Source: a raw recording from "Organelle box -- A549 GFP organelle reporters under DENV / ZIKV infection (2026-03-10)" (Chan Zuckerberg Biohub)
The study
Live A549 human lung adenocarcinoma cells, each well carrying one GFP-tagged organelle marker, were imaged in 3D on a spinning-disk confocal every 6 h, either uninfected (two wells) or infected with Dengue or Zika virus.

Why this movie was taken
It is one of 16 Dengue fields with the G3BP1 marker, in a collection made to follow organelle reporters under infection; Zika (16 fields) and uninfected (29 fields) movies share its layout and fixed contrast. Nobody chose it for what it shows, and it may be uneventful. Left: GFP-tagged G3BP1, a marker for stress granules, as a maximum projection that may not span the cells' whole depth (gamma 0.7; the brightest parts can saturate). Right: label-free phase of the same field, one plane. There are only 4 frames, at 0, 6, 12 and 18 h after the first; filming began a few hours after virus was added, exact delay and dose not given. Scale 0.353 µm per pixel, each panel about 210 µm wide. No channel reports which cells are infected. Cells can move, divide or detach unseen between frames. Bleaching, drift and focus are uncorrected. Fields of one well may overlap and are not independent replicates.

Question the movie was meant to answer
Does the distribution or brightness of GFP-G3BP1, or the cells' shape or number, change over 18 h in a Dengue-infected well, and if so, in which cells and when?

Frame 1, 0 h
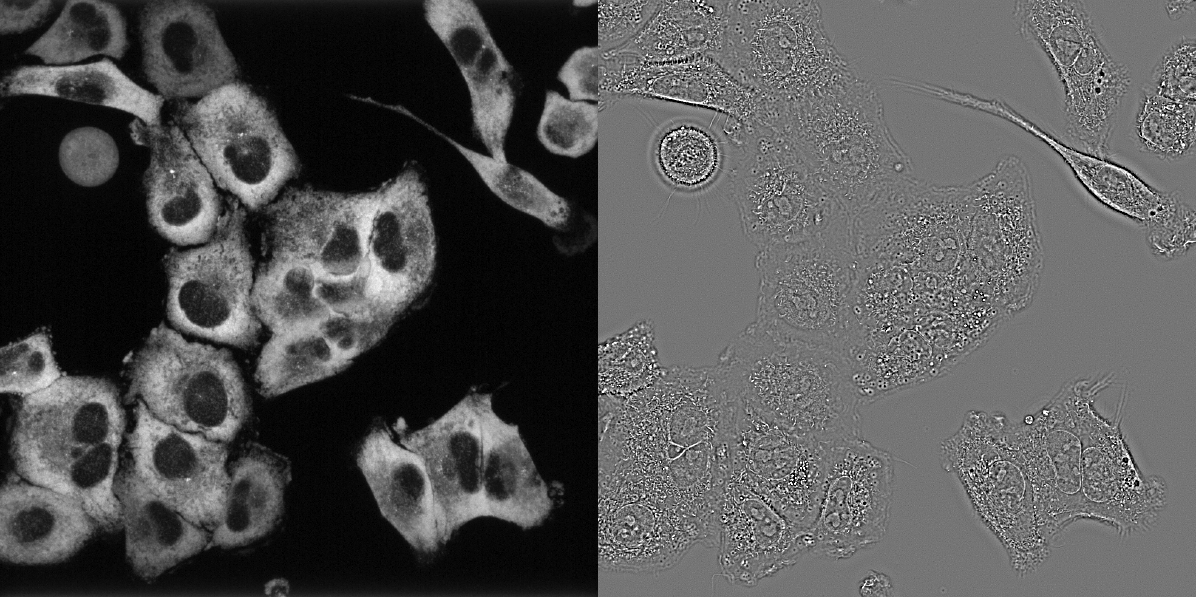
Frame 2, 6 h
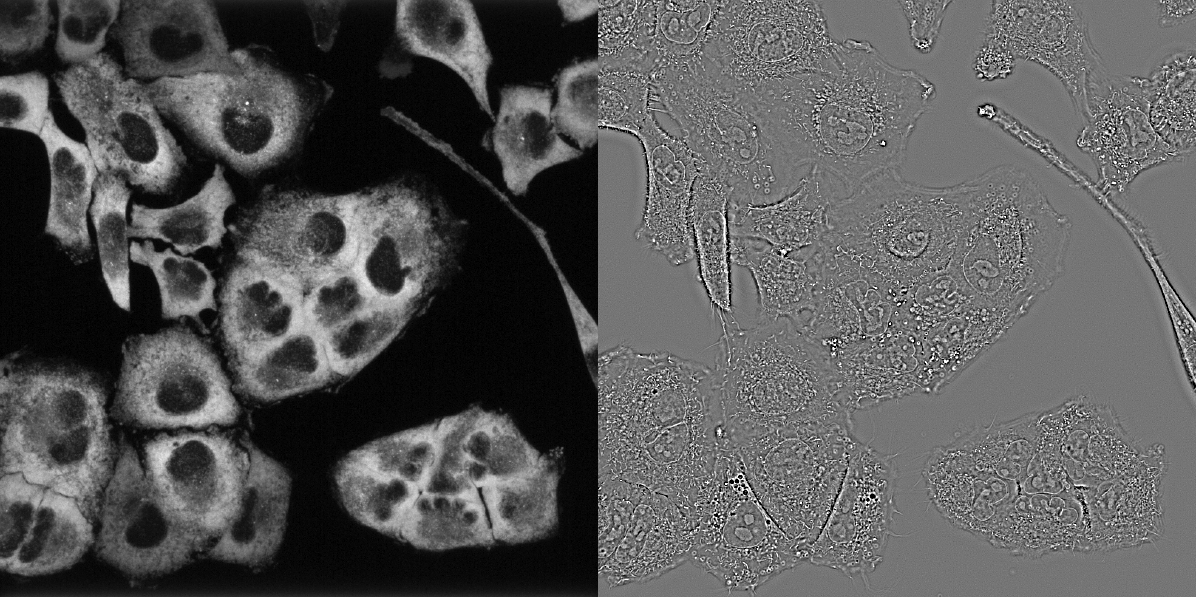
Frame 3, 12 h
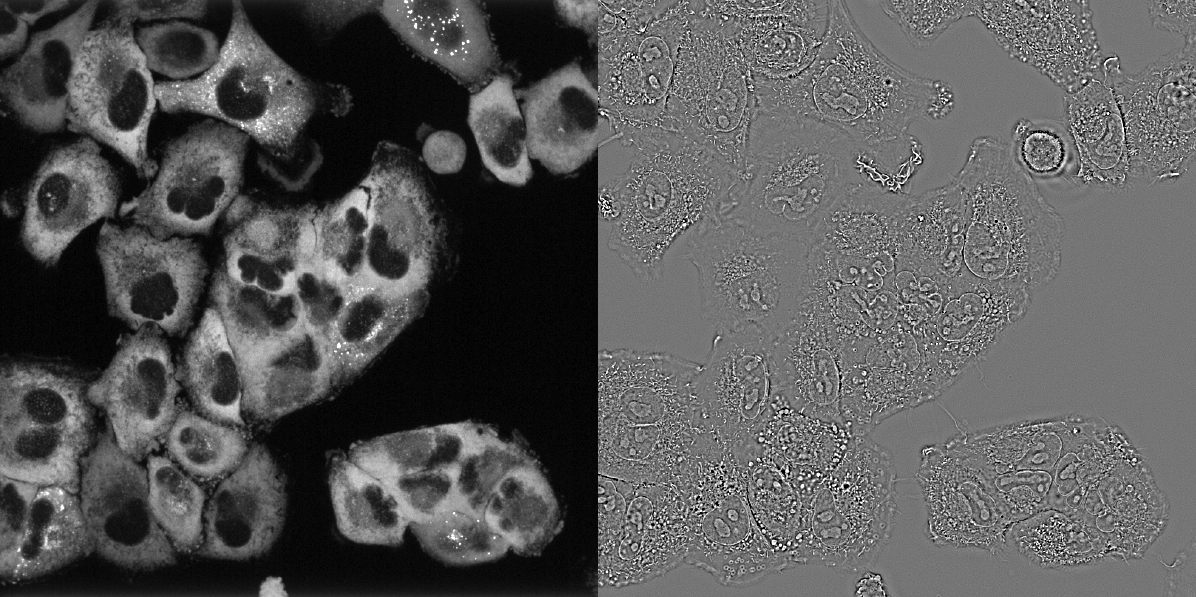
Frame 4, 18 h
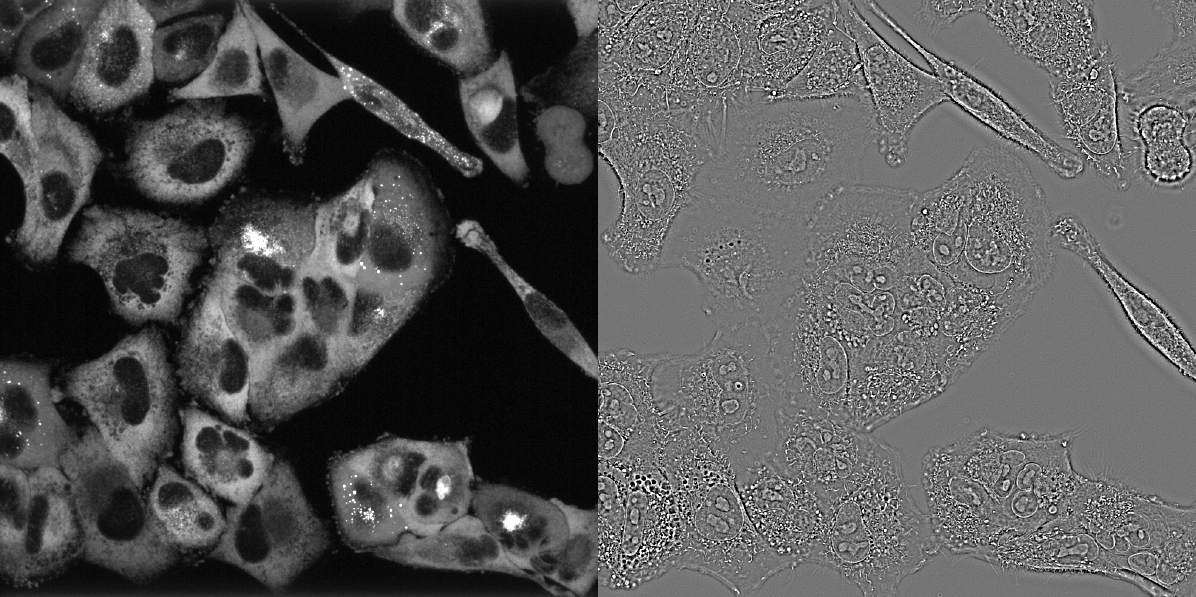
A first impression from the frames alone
A G3BP1-poor zone cupped by the nucleus becomes the cell's brightest, smooth body. At 12 h the zone held by the nucleus contains less G3BP1 than the cytoplasm. At 18 h a smooth, rounded, bright body occupies that position without visible grains. The sign of the G3BP1 contrast reverses, which growth of a stress granule alone does not readily explain. A compartment that excluded G3BP1 may have begun to recruit it, or a large homogeneous condensate may have filled the zone. Dengue replication membranes are one candidate, but there is no viral label.

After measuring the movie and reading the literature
Organelle zone beside nucleus fills with G3BP1
In one cell of a Dengue-infected well, a patch beside the nucleus that held half as much of the stress-granule protein G3BP1 as the cytoplasm held twice as much six hours later, in a smooth body about 9 micrometres wide; a few cells in one other Dengue field and one Zika field changed in a similar way, and none of 13 patches measured in two uninfected fields clearly did.

The tests that would settle the mechanism, a viral or ER stain, FRAP and the z-stack, were not available. What follows separates what is seen from what is inferred.

G3BP1 normally spreads through the cytoplasm. Beside the nucleus lies a crowd of membranes that leaves less room for cytosolic protein, so a G3BP1-poor patch there is unremarkable. Uninfected cells show it too (13 zones, ratio to nearby cytoplasm 0.49-1.03, median 0.73). The finding's first half is therefore ordinary.

The second half is real in this one cell. The zone held by the crescent nucleus had half the cytoplasmic signal at 12 h (274 against 546 and 514) and twice at 18 h (667 against 317 and 313). The body is about 9 µm wide, smooth and unsaturated. It exceeds the same cell's 99th percentile six hours earlier, although the field dimmed by about a tenth. But the cytoplasm also fell, whole-cell signal dropped by 23%, and the body is graded rather than uniform. In phase, coarse organelles filled the zone at 12 h and lie around a finer-textured body at 18 h.

Similar changes exist but are not general. Of 12 infected bodies chosen by eye, 5 reached at least 1.4 times nearby cytoplasm, one 1.18 and 6 stayed below 1.0. Of 6 pairs followed by eye, 4 inverted. Enrichment of at least 1.4 was measured in 2 of 3 other infected movies (DENV_13, ZIKV_6), not in DENV_6, and in neither uninfected movie. The choice was unblinded, and three automatic detectors failed, so I give no rate. One cell went from a diffuse patch to a bright cluster; a sequence of stages is untested.

My preferred explanation, at about 55%, is inference: infected cells gather replication membranes on one side of the nucleus, and G3BP1 accumulates there, probably with RNA. Compartments of this place and size are published, as is G3BP1 with Zika dsRNA and DENV-2 RNA. A condensate independent of those membranes remains open. The maximum projection could exaggerate a bulge of organelle-free cytosol or hide an engulfed or overlying cell; brightness above the cell's earlier maximum range and the absence of a second nucleus weaken these but do not exclude them.

The record has no paper and reports no such result. The nearest paper opened, PMC6613768, shows G3BP1 at Zika replication sites in fixed cells. What is left is the live switch in one well-measured cell, not found in my searches.

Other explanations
1. Homogeneous G3BP1 or RNP condensate that displaces organelles, not tied to replication membranes (about 20%). For: low GFP texture, finer phase texture, coarse organelles at the edge. Against: brightness is graded and merges into cytoplasm on one side. Phase does not separate it from the main reading: SD in other bodies is 25-45, and in uninfected zones 37-47. FRAP or hexanediol not available.
2. Thick organelle-free cytosol beside the nucleus, with the rest of the cell thinning (about 13%). The maximum projection could exaggerate this, and the z-stack needed to exclude it is not available. For: cytoplasm elsewhere fell to 0.6 and whole-cell signal by 23%. Against: the body (687) exceeds the same cell's 99th percentile at 12 h (563); rounded thick cells read only 333 at 12 h and about 205 at 18 h, though expression differs.
3. Engulfed or overlying cell or fragment (about 7%); projection could also hide this. For: rounded outline, cupped nucleus, dark upper rim. Against: no second nucleus or overlying outline seen in the one phase plane; nucleus already crescent-shaped and the zone present at 12 h.
4. Different cell in the two frames (about 3%).
5. Saturation or display scaling: excluded, no saturated pixel in the cell. Focus alone is unlikely, since the nucleus stays dark while the neighbouring zone inverts.
Growth of one classical stress granule fits poorly for this smooth body, but granular clusters occur at the same site in other cells.

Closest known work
Nearest: PMC6613768 (opened, passages): in Zika-infected cells, normally diffuse G3BP1 strongly colocalises with dsRNA and co-sediments with replication complexes. Same: G3BP1 at flavivirus replication sites. Differs: fixed-cell staining, Zika, no time course of one zone. What is left as new is only the live change, in one well-measured cell, from low to high G3BP1 at one juxtanuclear place as a smooth body.
PMC4081823 (opened, passages): G3BP1 colocalises with DENV-2 RNAs at 24 h in HuH-7, some as puncta with sfRNA; no rise in stress granules. Differs: fixed cells; no large smooth body in the passages read.
PMC13288479 (opened, passages): WNV and Zika replication vesicles cluster on one side of the nucleus at the MTOC in A549, vimentin-caged and aggresome-like; G3BP1 showed stress granules in about 30% of WNV-infected cells. Differs: the passages do not describe Dengue or G3BP1 filling the cluster.
PMC10754076 (opened, passages): live imaging of flavivirus ER converging into perinuclear compartments of 50-300 µm2. Differs: ER marker; the passages returned do not mention G3BP.
PMC10830107 (opened, passages): G3BP1 condenses untranslated WNV, Zika and SARS-CoV-2 RNA, linked to disruption of replication organelles. Differs: no smooth juxtanuclear body in the passages read.
PMC8435300 (opened, passages): Zika factories by tomography, with possible RNPs; no G3BP1 described in the passages read.
PMC12282152 (not opened; abstract): arterivirus proteins recruit G3BP1 to replication sites without stress granules. Differs: other virus family.

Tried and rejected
Three automatic detectors for isolated bright bodies were rejected: in the galleries, which showed only main-movie hits, most were ordinary perinuclear cytoplasm; hits also occurred in all uninfected frames. They are not evidence for or against, so no unbiased rate exists. The hand-marked ratio depends on cell choice and on point placement; some points missed the centre, which may explain part of the 6 of 12 below 1.0 but was not re-measured. Centrosome-like spots raise some uninfected values. Closed redistribution was not shown (whole-cell signal -23%). A claim that other bodies stay granular in phase, unlike the target, was withdrawn: one DENV_13 body (SD 25) and one main-movie body at 12 h (SD 27) are as low as the target (26). A claim of repetition in 3 of 3 infected movies was narrowed to 2 of 3. Not opened (limit of five): DENV_2, ZIKV_9, uninfected1_11, uninfected2_6.

